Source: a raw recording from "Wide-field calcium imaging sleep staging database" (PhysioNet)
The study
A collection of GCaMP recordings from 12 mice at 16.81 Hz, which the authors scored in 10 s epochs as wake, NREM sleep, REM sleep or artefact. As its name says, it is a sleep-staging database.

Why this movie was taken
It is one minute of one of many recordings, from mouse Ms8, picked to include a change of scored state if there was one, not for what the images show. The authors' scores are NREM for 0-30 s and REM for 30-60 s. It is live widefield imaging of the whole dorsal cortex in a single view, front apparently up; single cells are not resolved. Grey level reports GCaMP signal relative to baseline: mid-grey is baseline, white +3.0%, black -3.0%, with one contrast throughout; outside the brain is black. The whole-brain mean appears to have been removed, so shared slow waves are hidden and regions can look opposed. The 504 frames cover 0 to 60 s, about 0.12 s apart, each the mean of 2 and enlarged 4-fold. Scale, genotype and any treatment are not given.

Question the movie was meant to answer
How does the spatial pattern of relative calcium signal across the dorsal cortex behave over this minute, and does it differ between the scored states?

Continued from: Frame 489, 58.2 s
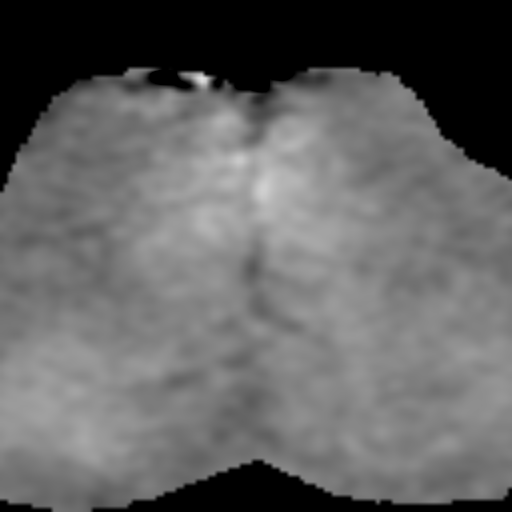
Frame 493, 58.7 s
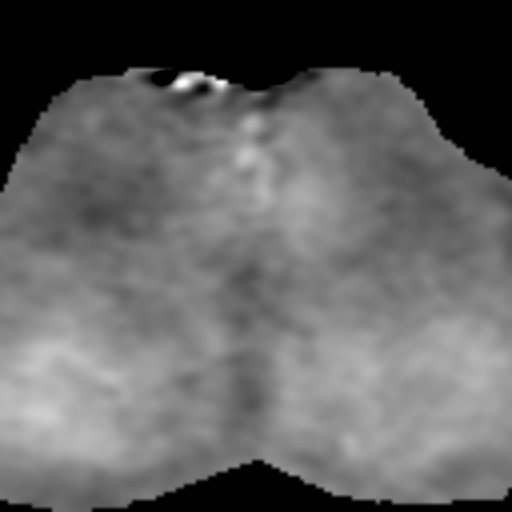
Visual and posterior parietal networks regain the lead on both sides within about 0.4 s, still in scored REM, so the uniform state at 58.2 s was only a brief pause. Posterior cortex brightens from 58.4 s, first and more strongly in the hemisphere that kept a remnant, and is broadly high on both sides by 58.7 s. Anterolateral cortex, probably motor and anterior somatosensory, falls over the same frames. Medial frontal cortex still leads on both sides at 58.4 s, then weakens, more in one hemisphere, so the networks overlap during the handover.

REM drive to visual cortex probably comes in repeated bouts, making the waning I inferred at 58.2 s a short fluctuation. This speed favours neurons, although mean removal may deepen the anterolateral lows. The thin vein-like branches lose contrast briefly around 58.3 s and are dark again by 58.6 s: a slow blood-volume change probably keeps them dark, while pulsation or movement varies them from moment to moment. The posterior midline low becomes broader and smoother, so retrosplenial cortex may contribute alongside the sinus.

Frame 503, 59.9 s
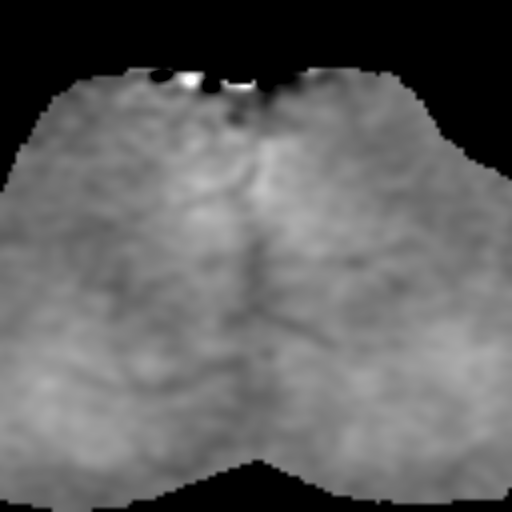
Visual and medial frontal networks again share the lead over anterolateral cortex, with the peak passing from visual to medial frontal, and the contrasts then soften as this minute ends in scored REM. Visual areas and the opposing anterolateral lows, probably motor and anterior somatosensory cortex, are strongest at 58.8-59.2 s, while medial frontal cortex, probably secondary motor and anterior cingulate, stays high in a smaller area. It strengthens on both sides at 59.3-59.5 s as visual activity halves and the anterolateral lows fill in, leaving moderate visual and medial frontal leads. The two networks therefore overlap but peak in turn, although mean removal makes a visual fall look like a frontal rise.

This repeats the sequence of 57.1-58.2 s, suggesting REM drive in bouts, though two do not make a rhythm. Vein-like branches remain dark beside the midline throughout, so blood volume probably underlies part of the slow signal there.

Across the minute, scored NREM mostly favoured anterior over posterior cortex, and REM more often visual plus medial frontal. Both states showed exceptions, the shift began before 30 s, and mean removal shapes every contrast.

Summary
Cortical neurons brighten GCaMP as calcium enters during activity, so each patch pools many cells. Mean removal leaves only how regions differ. In scored NREM, anterior cortex, probably motor and anterior somatosensory, repeatedly led posterior parietal and visual cortex, in surges roughly 0.4-1.3 s apart (for example 0.7, 2.7, 4.7, 7.4, 20.0 s) and almost steadily at 13.1-17.9 s. The lead reversed briefly at 9.4-10.0, 11.3-11.6 and 22.3-22.5 s. Slow waves engaging networks with varying timing or strength probably explain this, but no travelling front was clear.

Posteromedial cortex rose from about 25 s, and posterior cortex mostly stayed relatively high across the scored change at 30 s. In scored REM, visual cortex led around 35.3-36.9 s against probable somatosensory cortex, then medial frontal cortex at 37.8-39.1 s. Both were usually above baseline at 43.9-47.0 and 56.5-59.9 s, yet traded weight within tenths of a second, as at 43.1-43.7 s. Anterior cortex led again at 49.3-53.8 s. Cholinergic and thalamic drive probably supports the REM pattern, but neither was measured.

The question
Yes, as a tendency. Visual cortex exceeded anterolateral cortex in about 24% of NREM and 74% of REM frames, and visual plus medial frontal cortex were jointly raised in about 4% and 62%. The front-to-back contrast also swung more widely and slowly in REM, with less delta-range fluctuation. Another recording of this mouse with the same scores showed the same tendencies. In other mouse work, occipital activity dominates REM, while NREM swings between that pattern and its opposite [PMC9653484], as here at 9.4-10.0 s. The exceptions (posterior lead in NREM, anterior lead at 49.3-53.8 s in REM) mean that no map alone identifies the state, and the shift began before 30 s. One transition, mean removal and blood signals prevent a general claim.

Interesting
1. Posteromedial cortex rose about 5 s before scored REM (25-29 s), as it did in the second NREM-to-REM recording of this mouse. Retrosplenial and visual networks may enter REM early, as reported elsewhere [PMC9653484]. Confidence is moderate, given 10 s scoring, possible blood signal and brief similar rises in NREM. Test: align many transitions to continuous EEG/EMG, with the mean retained, and compare NREM bouts ending in waking.

2. Anterior cortex regained the lead for about 4.5 s within REM, with medial frontal cortex far stronger than in NREM, then reversed in about 0.3 s. This may be phasic motor recruitment, a brief arousal or an NREM-like intrusion; elsewhere the opposite-to-REM pattern is rare in REM and commoner in waking [PMC9653484]. The pattern is fairly certain, its cause unknown; the second recording also had an anterior lead within REM. Test: record EEG, EMG, whisker and eye movements, and score in shorter epochs.

3. The midline strip and vein-like branches were brighter than their surroundings in NREM, crossed over near 30 s and became darker in REM, most clearly at 43-47 and 54-60 s. The second NREM-to-REM recording did the same; two wake-NREM recordings did not. Growing REM blood volume [PMC7758068] incompletely corrected is the likely cause, so slow changes, especially near the midline, need caution; the fast swaps do not. Test: image reflectance or a calcium-insensitive fluorophore simultaneously, track motion, and check whether the neuronal pattern survives correction.

